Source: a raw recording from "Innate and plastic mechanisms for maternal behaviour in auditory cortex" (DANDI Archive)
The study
Pups away from the nest emit ultrasonic distress calls, and virgin female mice can learn to retrieve them while co-housed with a mother and litter. The authors imaged calcium in excitatory or inhibitory neurons of the auditory cortex of female mice during tones, recorded pup calls and calls morphed to be faster or slower.

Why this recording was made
It is one of many, and was not chosen for what it shows. It is a baseline session in a pup-naive C57BL/6 virgin, before co-housing; the same mouse was also imaged at later stages. Prototypical pup calls (those with the most common interval between syllables; 71b, j6a and 61f in the session name) were played, but sound times are not stored. One grey panel shows a calcium indicator (type not recorded) in excitatory neurons in vivo; a cell brightens as calcium rises with firing. The clip covers 59.14 s, 232 frames about 0.26 s apart, from late in the recording (raw frames 930-1163 of 1220). Frames are a running mean of 3 (0.8 s), lightly smoothed, with fixed contrast and gamma 0.7. Motion and bleaching are uncorrected, so shifts of the image may change brightness. Scale is not recorded; the picture may be rotated or mirrored.

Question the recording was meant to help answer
How do excitatory neurons in the auditory cortex of a female without pup experience respond, if at all, to prototypical pup calls?

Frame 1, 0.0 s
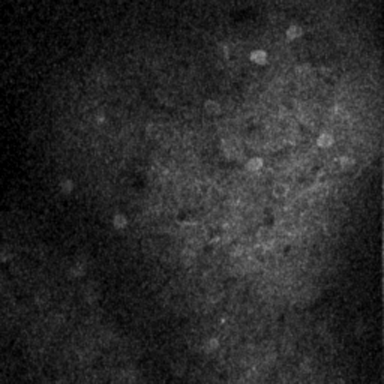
Excitatory neurons of the auditory cortex sit here in a felt of their own dendrites and axons, in a female that has never cared for pups. Sound reaches these cells through thalamic and local excitatory inputs, while inhibitory neurons limit how many fire and for how long. Spikes open voltage-gated calcium channels, and the indicator reports the calcium that enters, rising quickly and decaying over roughly a second as calcium is pumped out. In auditory cortex generally, excitatory responses are sparse and vary between trials, so prototypical pup calls may recruit only a few cells at a time, or none visibly.

At this moment the network looks quiet. Most labelled somata barely stand out from the diffuse neuropil, and several are faint rings, as expected when the indicator stays in the cytoplasm around a dark nucleus. A handful of cells are brighter and filled across the nucleus; they could be firing, but strong expression with indicator in the nucleus is at least as likely, and only a change over time can separate the two. Small dark gaps are probably unlabelled cell bodies or vessels. The uneven neuropil glow probably reflects expression and optical access more than local activity.

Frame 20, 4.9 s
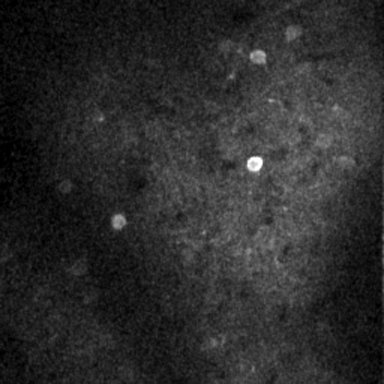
Three excitatory neurons fire at different times while most of their neighbours stay near baseline, so activity here is sparse and not synchronous. The cell at the left edge of the brighter neuropil brightens by 0.8 s, fades over the next seconds and rises again at 4.9 s. The upper neuron rises by 2.6 s, when a thin process below it, probably its dendrite, also stands out, then decays over about two seconds as calcium is cleared. The central neuron jumps between 4.1 and 4.9 s to the strongest signal so far, probably a burst of spikes. Its rim outshines its centre, as expected for calcium indicator in cytoplasm around a nucleus.

These changes show that steady expression alone does not explain these three bright cells. The neuron to the right of the central one dims, through falling calcium or a small focus shift. Without sound times, the near-coincident rise of two cells at 4.9 s could be call-evoked or spontaneous.

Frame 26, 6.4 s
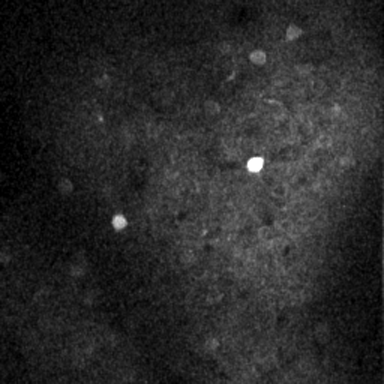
Two neurons hold high calcium together while the upper one recovers, so the activity stays confined to a few cells. The central neuron climbs further by 5.1 s and remains at the top of the display range through 6.4 s. Continued spiking probably sustains it, although slow clearance after one large burst could look the same because clipping hides the peak and any early decay. Clipping also explains why its dim centre disappears, so this is not evidence of calcium entering the nucleus.

The left-edge neuron rises more gradually, mostly by 5.6 s, then plateaus, suggesting added spikes rather than decay from its earlier event. The upper neuron fades slowly as calcium is cleared. A curved process in the lower neuropil, probably a dendrite, stands out at 5.1–5.4 s and then fades, through brief calcium entry or a focus change. By 6.4 s several faint rings are clearer and the upper-right cell's outline has changed, which favours a slight focus shift over newly recruited neurons.

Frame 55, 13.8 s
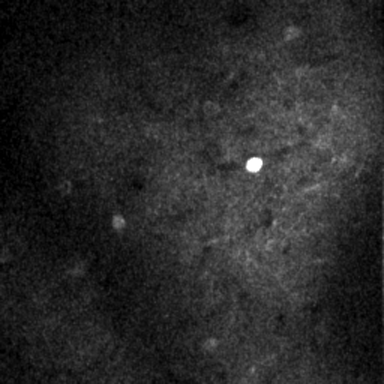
The central and left-edge neurons lose calcium and then regain it together, probably because firing pauses and resumes. By 9.0 s the central cell has fallen far enough for its dimmer interior to reappear, so calcium was being cleared faster than it entered. Both neurons rise again from about 10 s, some six seconds after their first joint rise. A faint soma well above the left-edge neuron brightens weakly with both joint rises. A resting soma nearby does not follow them, so a shift of the whole left side is an unlikely cause. Shared input, perhaps a repeated call, could link these cells, but two coincidences without sound times cannot separate it from spontaneous activity.

The left-edge neuron then fades by 13.8 s. The central one stays clipped, but the part of it at the display ceiling shrinks steadily from about 11.5 s with no new jump. It is therefore probably clearing calcium too, from a much higher peak, and the two cells need not have diverged. The upper neuron nearly disappears, through calcium clearance and perhaps by leaving the focal plane, as several rings do by 13.8 s. Strong activity remains sparse.

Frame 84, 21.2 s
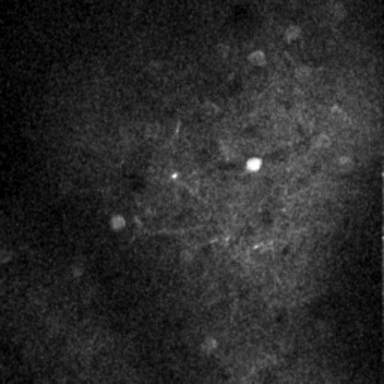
The central neuron probably fires a new burst near 16.5 s, which helps to keep its calcium high until about 20 s. The part of it at the display ceiling shrinks from 13.8 to 16.1 s, doubles by 16.9 s and then shrinks again, until grading returns at 21.2 s. Separate bursts with clearance over seconds between them explain much of this plateau, so constant strong spiking is not required, although clipping could hide smaller bursts. The left-edge neuron brightens modestly just after the central one, by 17.4 s, so the two still share a rise. It then steps up without the central neuron from 20.2 s and more than doubles by 21.2 s.

The upper neuron brightens by 16.1 s, half a second before the central burst, fades by 18.7 s and returns weakly at 20.0–21.2 s. It may be firing, but faint rings and thin processes also sharpen around the second return, favouring some focus change. A bright spot left of the central cell, elongated at 20.0 s and compact at 21.2 s, is probably a dendrite or axon crossing the plane; local calcium entry is also possible. No broad recruitment is visible.

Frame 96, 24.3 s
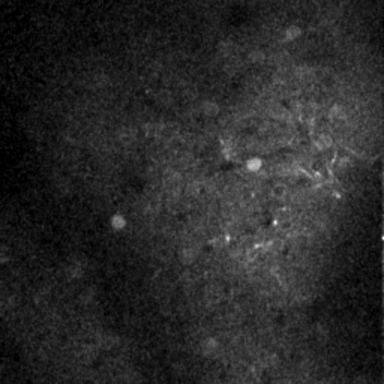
The central neuron has probably stopped its strong firing and is clearing calcium: its signal falls smoothly from 21.2 to 24.3 s, with no new jump. It remains bright three seconds into the decline, consistent with clearance over seconds or a few remaining spikes. The left-edge neuron fires meanwhile: its signal climbs by about half between 22.0 and 23.0 s and falls back by 24.3 s, a calcium transient without a central counterpart. It also shows that a general loss of signal does not explain the central fall. The upper neuron fades gradually, probably through calcium clearance.

Thin branches right of the central cell, barely visible at 23.8 s, stand out by 24.3 s along with small spots lower in the neuropil. Nearby rings and dark gaps keep their form across this moment, which favours calcium entering dendrites or axons of neurons whose somata lie outside this plane. A depth shift too small to alter those landmarks remains possible, because scattered processes sharpen together. No new soma clearly becomes active.

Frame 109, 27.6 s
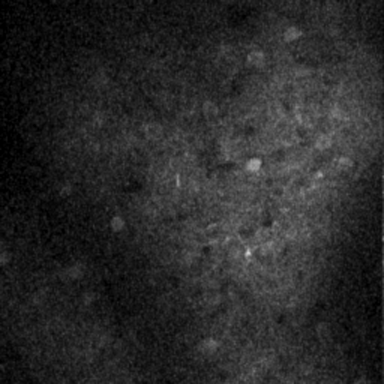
The central neuron has settled into a slow, shallow decline, with no new jump suggesting a burst. It is still bright about six seconds after it began to recover, longer than simple clearance of its last strong firing should take. Either a few spikes continue or high indicator content keeps its resting signal up. The left-edge neuron continues to recover from its transient near 23 s, dimming gradually to 27.6 s as calcium is cleared, though a focus shift could contribute.

The fine branches right of the central cell fade over about a second, while lower processes peak at 24.8–25.3 s and then weaken. By 26.1 s a different bright point stands out beside the lower process. The rings and dark gaps among these processes look much the same throughout, so brief calcium entry into dendrites or axons can explain them at least as well as depth drift, which would have to be very small. The upper neuron becomes slightly clearer at 27.6 s, too faintly to call active. No broad recruitment is visible.

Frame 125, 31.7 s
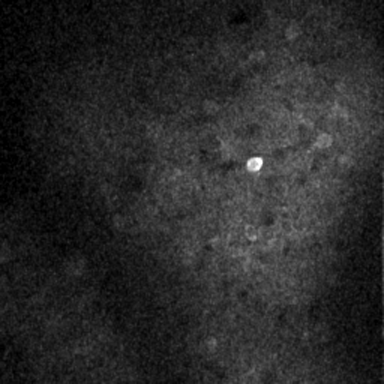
The central neuron fires strongly again after a quiet spell: it stays near a low, roughly level signal from 28.4 to 31.0 s, then jumps by 31.7 s until its rim outshines its centre. A new burst letting calcium into the cytoplasm fits best, because neighbouring neuropil does not brighten with it. The level stretch before the jump supports high indicator content as the source of much of its resting brightness.

Earlier, two other neurons brighten by 28.4 s while the central one does not. The upper neuron is one of them; it loses half its signal by about 30 s, consistent with a brief calcium transient. The other, below the central cell beside a dark gap, peaks at 28.7 s and is lost by 29.7 s. Firing is plausible, but it vanishes faster than the other transients, and shifting processes and gap outlines suggest that focus contributed. Shared input, perhaps a call, or chance could explain their pairing.

The small ring at 31.7 s lies beside that lower neuron's former place, so it is probably a different cell or part of one. The left-edge neuron is lost from about 28 s and a resting soma beyond it disappears too, so that side has probably left the plane. Its absence from the new burst therefore cannot be read as silence.

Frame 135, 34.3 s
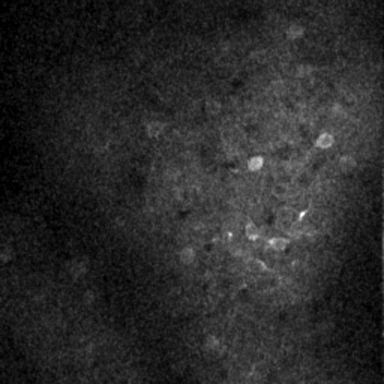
The central neuron clears the calcium from its latest burst: its signal falls over roughly two seconds, then changes little from 33.5 to 34.3 s. The bright rim blends into the interior as the cytoplasmic signal falls. Return to a still-bright level supports high indicator content, rather than constant strong firing, as a main source of its resting signal.

Two other neurons step up together between 33.8 and 34.3 s: the one right of the central cell, already a faint ring, becomes a crisp bright one, and a soma below the dark gap emerges from near background. Their signals more than double within half a second while the central neuron barely changes, so both are probably firing, perhaps on shared input such as a call. Depth drift adds to the scene: the ring beside the lower soma had been building for about five seconds, and faint rings and dark gaps change outline. Drift may exaggerate the two rises, but it is much slower than they are.

The processes follow separate courses. A spot left of the lower somata peaks near 33.0 s, while a short segment to their right builds from 33.5 s. Local calcium entry into dendrites or axons is possible, as is neurites slanting through the moving plane.

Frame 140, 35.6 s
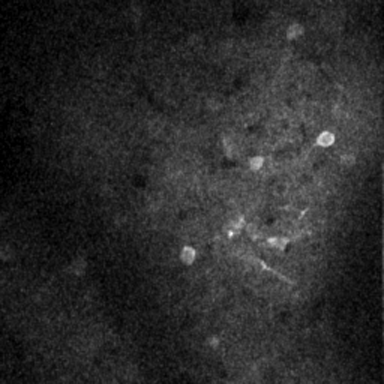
A second neuron on the left, nearer the centre of the neuropil than the left-edge neuron, probably begins to fire: its soma brightens gradually from about 34.5 s, then steps up by 35.6 s. The slow part could be this inner-left cell coming into focus, but the final step is faster than the drift around it, as expected when spikes admit calcium. A patch around the bright spot to its right also brightens between 35.3 and 35.6 s, perhaps a soma or dendrites sharing its input.

The neuron right of the central one keeps brightening to 35.6 s, with a thin process, probably its dendrite, reaching down from it. The soma below the dark gap stays bright alongside it. Further spiking fits both, although a better focus could add to their signal.

The central neuron dims toward its resting level, as expected when calcium is cleared. The lower oblique process lengthens while the short segment above it fades and dark gaps sharpen, strengthening the case for depth drift. Firing still appears confined to a few cells: the inner-left neuron starts more than a second after the two to its right, so all three do not share an onset.

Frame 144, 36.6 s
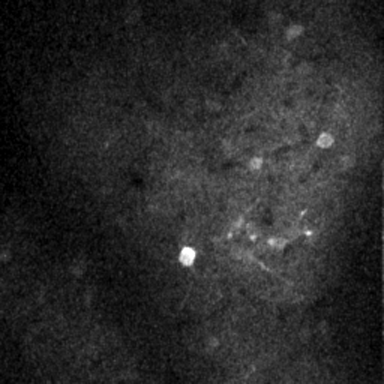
The inner-left neuron fires strongly, confirming the activity suspected at 35.6 s: its soma brightens from 35.6 to about 36.4 s, reaches the top of the display range and holds. A burst admitting calcium explains this best, because the cell's outline barely changes while most nearby structures stay level or dim. Frame averaging could stretch one rapid onset into this ramp, and clipping hides any further rise. A faint line below the soma shows from about 36.1 s, perhaps its dendrite carrying calcium from the same spikes, though drift could also reveal it.

The central neuron stays low, so it takes no part in this event. The neuron to its right loses its bright rim, through calcium clearance or loss of focus.

The patch beside the bright spot shows a straight process at 36.1–36.4 s and then fades, while another point brightens to the right of the lower somata. Local calcium entry is possible, but drift through slanting neurites fits these opposing changes.

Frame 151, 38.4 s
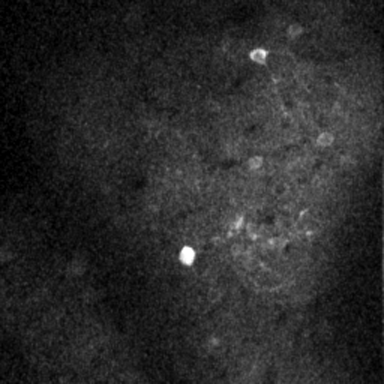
The upper neuron begins firing while the inner-left neuron holds high calcium. Its soma is nearly absent at 37.4 s, appears by 37.9 s and brightens to 38.4 s as a ring around a dark nucleus. A thin, beaded process below it emerges by 38.1–38.4 s, probably a dendrite carrying calcium from the same spikes. Focus probably contributes, because a curved process lower in the neuropil and several dark gaps emerge too, but the soma's rise is far larger than any of these changes.

The inner-left neuron probably keeps spiking: the clipped part of its soma goes on growing until about 37.6 s, and it is still clipped at 38.4 s. The two onsets are about two seconds apart, so they share no common start. The neuron right of the central one dims steadily, and the central one slightly, through calcium clearance or loss of focus. Strong activity still involves only two cells.

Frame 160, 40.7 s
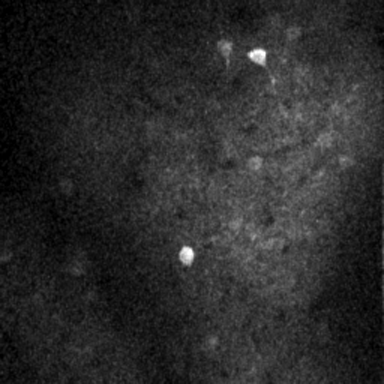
The upper neuron keeps firing while the inner-left neuron starts to recover, so strong activity is passing between cells rather than spreading. The upper soma gains signal to 38.9 s, eases by 39.9 s and rises again by 40.7 s, probably from renewed spikes. Its nuclear gap fills in, through cytoplasm above or below the nucleus entering focus or near-clipping brightness. Its beaded process fades by 39.9 s and only the part nearest the soma returns, so drift affects this dendrite as well as calcium.

The inner-left neuron drops back toward the display range, and its grading returns by 40.7 s, consistent with calcium clearance as spiking slows.

A neuron beside the upper one, a faint smudge before, stands out by 40.5 s with a tapering process, probably a dendrite. Its signal roughly triples within half a second, in step with the upper neuron's second rise, so firing on shared input is plausible. The lower curved and oblique processes vanish over the same interval and a resting soma on the far left reappears, so a depth shift probably contributes. The central neuron barely changes.

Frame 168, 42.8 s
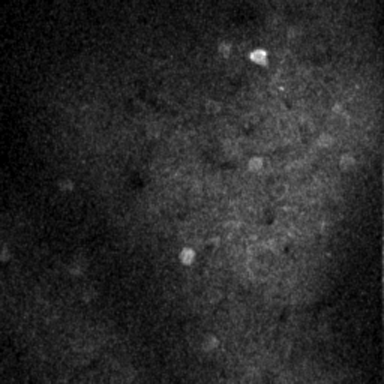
The upper neuron adds a further burst before recovering, while the inner-left neuron is already recovering. The inner-left neuron clears calcium steadily from 40.7 to 42.8 s, with no new jump, so its spiking has probably slowed or stopped. The upper soma gains signal until about 41.5 s, then loses nearly a third of it by 42.8 s, and its dimmer nucleus reappears inside a bright rim. Calcium clearance explains this, although a shift toward mid-soma would also reveal the nucleus.

The upper neuron's process sharpens by 41.5 s and meets a second, beaded limb in a V. The limb may be a branch, or a neurite of another cell crossing it. Dendritic calcium fits the process, which sharpens as its soma peaks, but scattered points elsewhere in the neuropil brighten at the same time and then fade, so depth drift contributes.

The neighbouring neuron peaks near 41.0 s and falls by more than half within about 1.5 s, the course of a brief calcium transient, which strengthens the case that it fired. It remains a little clearer than before, as expected if the plane also moved. The central neuron stays nearly level.

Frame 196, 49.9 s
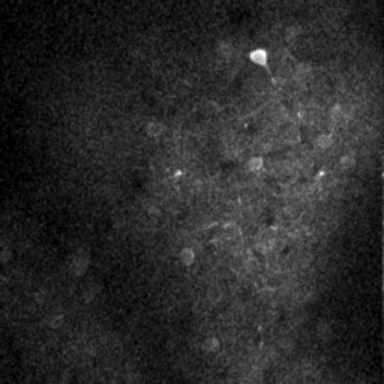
The upper neuron keeps calcium high through repeated bursts while the inner-left neuron returns toward its resting signal. The upper soma rises at 43.3–43.8 s, near 46.5 s and again from 48.6 to 49.9 s, and between these loses a third to nearly half of its signal as calcium is cleared. A train of bursts, rather than one sustained response, best fits this course. The process leaving its base reappears at 49.9 s, probably a dendrite carrying the same calcium, with focus contributing.

The inner-left neuron dims to 45.1 s, nearly doubles by 46.1 s and then fades to a faint ring. The upper neuron rises at about the same time, and neuropil landmarks look stable, so a few spikes are the likelier cause. The central neuron also brightens briefly, by nearly twofold between 48.6 and 49.2 s, a small transient that ends within about a second.

At 47.6 s a soma to the left of the upper neuron's territory stands out and then fades over about two seconds, consistent with a brief transient. Branches right of the upper neuron light up from 46.9 s without a change in nearby rings and gaps, so calcium in dendrites or axons, perhaps from input shared with that soma, fits better than drift. Bright points flanking the central neuron build from 48.6 s, probably neurites.

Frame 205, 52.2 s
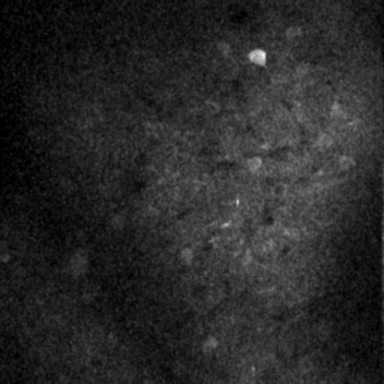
The upper neuron fires a further burst and then begins to clear calcium. Its soma peaks near 50.4 s, shows only a slight new rise at 51.7 s and dims by about a quarter from its peak by 52.2 s, so its spiking has probably slowed. A faint soma outside the brighter neuropil, below and beyond the left-edge neuron's place, also brightens from 49.9 to 50.7 s and fades over the next second, a small transient that overlaps the upper neuron's rise. Shared input, perhaps a call, or chance could explain the pairing.

The process at the upper neuron's base fades sooner, from about 50.7 s, and is almost gone by the end. Calcium can fall faster in a thin dendrite than in the soma, but a depth shift may contribute, because dark gaps above the central neuron sharpen over the same interval.

The bright points flanking the central neuron fade one after the other, the left by 51.2 s and the right by 52.2 s. A short segment near the right margin appears at 51.2 s and weakens within about a second, while a point below the central neuron strengthens. Brief local calcium entry or neurites crossing a moving plane could produce this staggered turnover. The central neuron stays near its resting signal.

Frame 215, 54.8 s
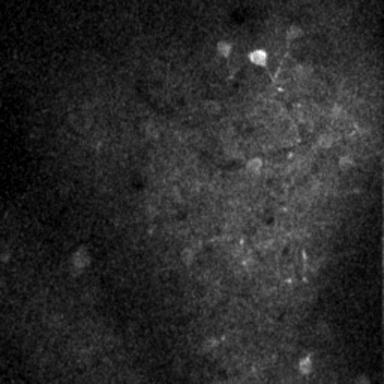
Three neurons rise together near 53 s, and three near 54.5 s, so small groups now share onsets. The neuron just left of the upper one probably fires a brief burst: its soma is faint at 53.0 s, stands out by 53.5 s with a tapering process below it, probably a dendrite, then fades through 54.8 s as calcium is cleared. The upper neuron gains signal at the same moment, so its dimming at 52.2 s was a lull, and a second neuron, far below the central one, emerges weakly. Neuropil landmarks hardly change at this onset, so a depth shift does not explain it.

Between 54.3 and 54.8 s the upper neuron and the far lower one rise again, the latter about twofold, and the faint far-left soma that brightened near 50 s joins them. Shared input, perhaps a repeated call, would explain such pairings, but without sound times chance cannot be excluded.

The upper neuron's base process returns from 54.0 s and the V by 54.8 s. The second limb runs up toward a faint soma on the right, favouring another cell's neurite over a branch. Points and short segments appear across the neuropil by 54.8 s, when its texture also changes, so a depth shift contributes there. The central neuron stays near its resting signal.

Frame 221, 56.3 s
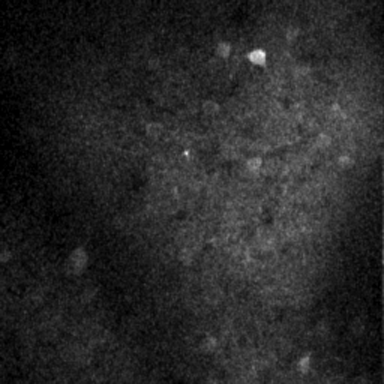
Three neurons peak together and then begin to recover: the upper neuron, the one far below the central cell and the faint far-left soma all reach their maxima near 55.0–55.3 s. By 56.3 s the upper neuron has lost about a quarter of its peak signal, and the other two about two fifths, with no new jump. Calcium clearance after a shared brief episode of spiking fits this best, although focus may contribute to the lower neuron's narrowing. The neuron just left of the upper one, which did not join this rise, fades slightly further.

The V's second limb fades by about 55.6 s, whereas the process at the upper neuron's base lasts to 56.1 s and is nearly gone at 56.3 s. Their separate losses support the limb belonging to another cell. Points in the lower neuropil fade early too, as faint rings and a narrow dark band, perhaps a capillary, emerge beside the central neuron, so depth drift probably contributes.

A compact point well left of the central neuron appears at 56.1 s and strengthens by 56.3 s; local calcium entry or a neurite entering the plane could cause it. The central neuron stays near its resting signal.

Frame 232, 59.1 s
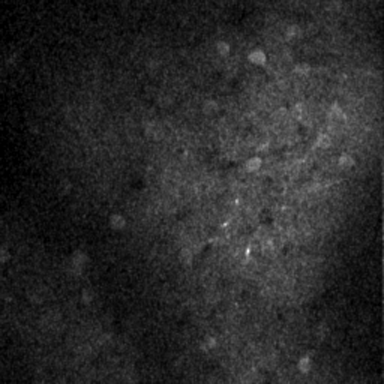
The upper neuron has probably stopped its strong firing and is clearing calcium: its soma dims from 56.3 s onward without a new jump, to less than half by 59.1 s. Its outline hardly changes and the central neuron stays near its resting signal, so drift alone does not explain the fall. The neuron far below the central one brightens again between 57.9 and 58.6 s, nearly doubling before it fades, probably from another short burst that the upper neuron does not share.

The left-edge neuron reappears faintly at 58.6 s and is clear by 59.1 s. A resting soma near it that had almost vanished returns at the same moment, so the plane moving back is likelier than firing. A long oblique process on the right and bright points below the central neuron appear at about the same time, while the compact point left of that neuron has faded, so drift may contribute to these as well.

Over the clip, strong activity passed among a few excitatory neurons, sometimes shared by two or three, often lasting seconds, without broad recruitment. Without sound times, this activity cannot be assigned to pup calls or to spontaneous firing.

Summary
Excitatory neurons in auditory cortex receive thalamic and local excitation, and inhibition limits their firing. Spikes admit calcium, which the indicator reports until it is cleared. In this pup-naive female, strong activity stayed in a few cells while most neurons and the neuropil remained near baseline.

The central neuron burst at about 4.5, 10 and 16.5 s, with calcium staying high to about 20 s, and again near 31.5 s. The left-edge neuron rose with its first three bursts and separately near 23 s. The neuron right of the central one and a soma below the dark gap rose together at 34 s, probably by firing. The inner-left neuron, a separate cell, held high calcium from about 36 to 40.7 s. The upper neuron fired repeatedly from 37.6 to 55.3 s, then recovered. Depth drift recurred, most strongly from about 29 to 34 s and near 38–41 s, and took the left-edge neuron out of the plane.

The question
This movie does not show whether these neurons respond to prototypical pup calls, because no change can be aligned with a sound. It partly limits what a response could look like: no broad, synchronous recruitment of somata is visible. Any response in this plane was therefore sparse, weak or hidden by averaging, clipping or drift. That would not be unusual: in awake rat auditory cortex, sounds typically drive strong firing in under 5% of neurons at any instant (PMC2214813).

The best candidates for shared input are the central and left-edge neurons at about 4.5, 10 and 16.5–17 s, the pair at 34 s, the upper neuron and its neighbour at 40 and 53 s, and the group of three near 54.5 s. Across the active cells, however, coincident onsets were not clearly more frequent than random timing would give, and no reliable rhythm emerged. One baseline session also cannot show an effect of experience.

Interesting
1. Long high-calcium periods were largely trains of bursts. The central neuron's plateau contains a new burst near 16.5 s, and the upper neuron rose and partly recovered about seven times in 18 s. Repeated sounds or ongoing network drive could cause this; clipping and an unknown indicator leave the spike pattern unclear. In mice trained on a sound, about 5% of layer 2/3 auditory cortex neurons gave prolonged bursts to it, and such bursts were largely absent in untrained mice (PMC7459331), so whether these bursts follow calls matters. Cell-attached recording with imaging below saturation, with and without calls, would test it.

2. The most active cell changed over the minute, from the central neuron to the inner-left and then the upper one. Local inhibition or changing inputs could cause this; so could independent firing. Confidence in a circuit mechanism is low, since the inner-left and upper neurons overlapped. Longer recordings with shuffled-timing controls could test for ordering, and silencing inhibitory neurons could test the mechanism.

3. Neurites brightened without a visibly active parent soma, right of the central neuron at 24.3 s and right of the upper neuron at 47 s. Nearby rings and dark gaps kept their form both times, which favours calcium in dendrites or axons over drift, though a very small depth shift is not excluded. A calcium-insensitive second label with fast volumetric imaging would separate them.

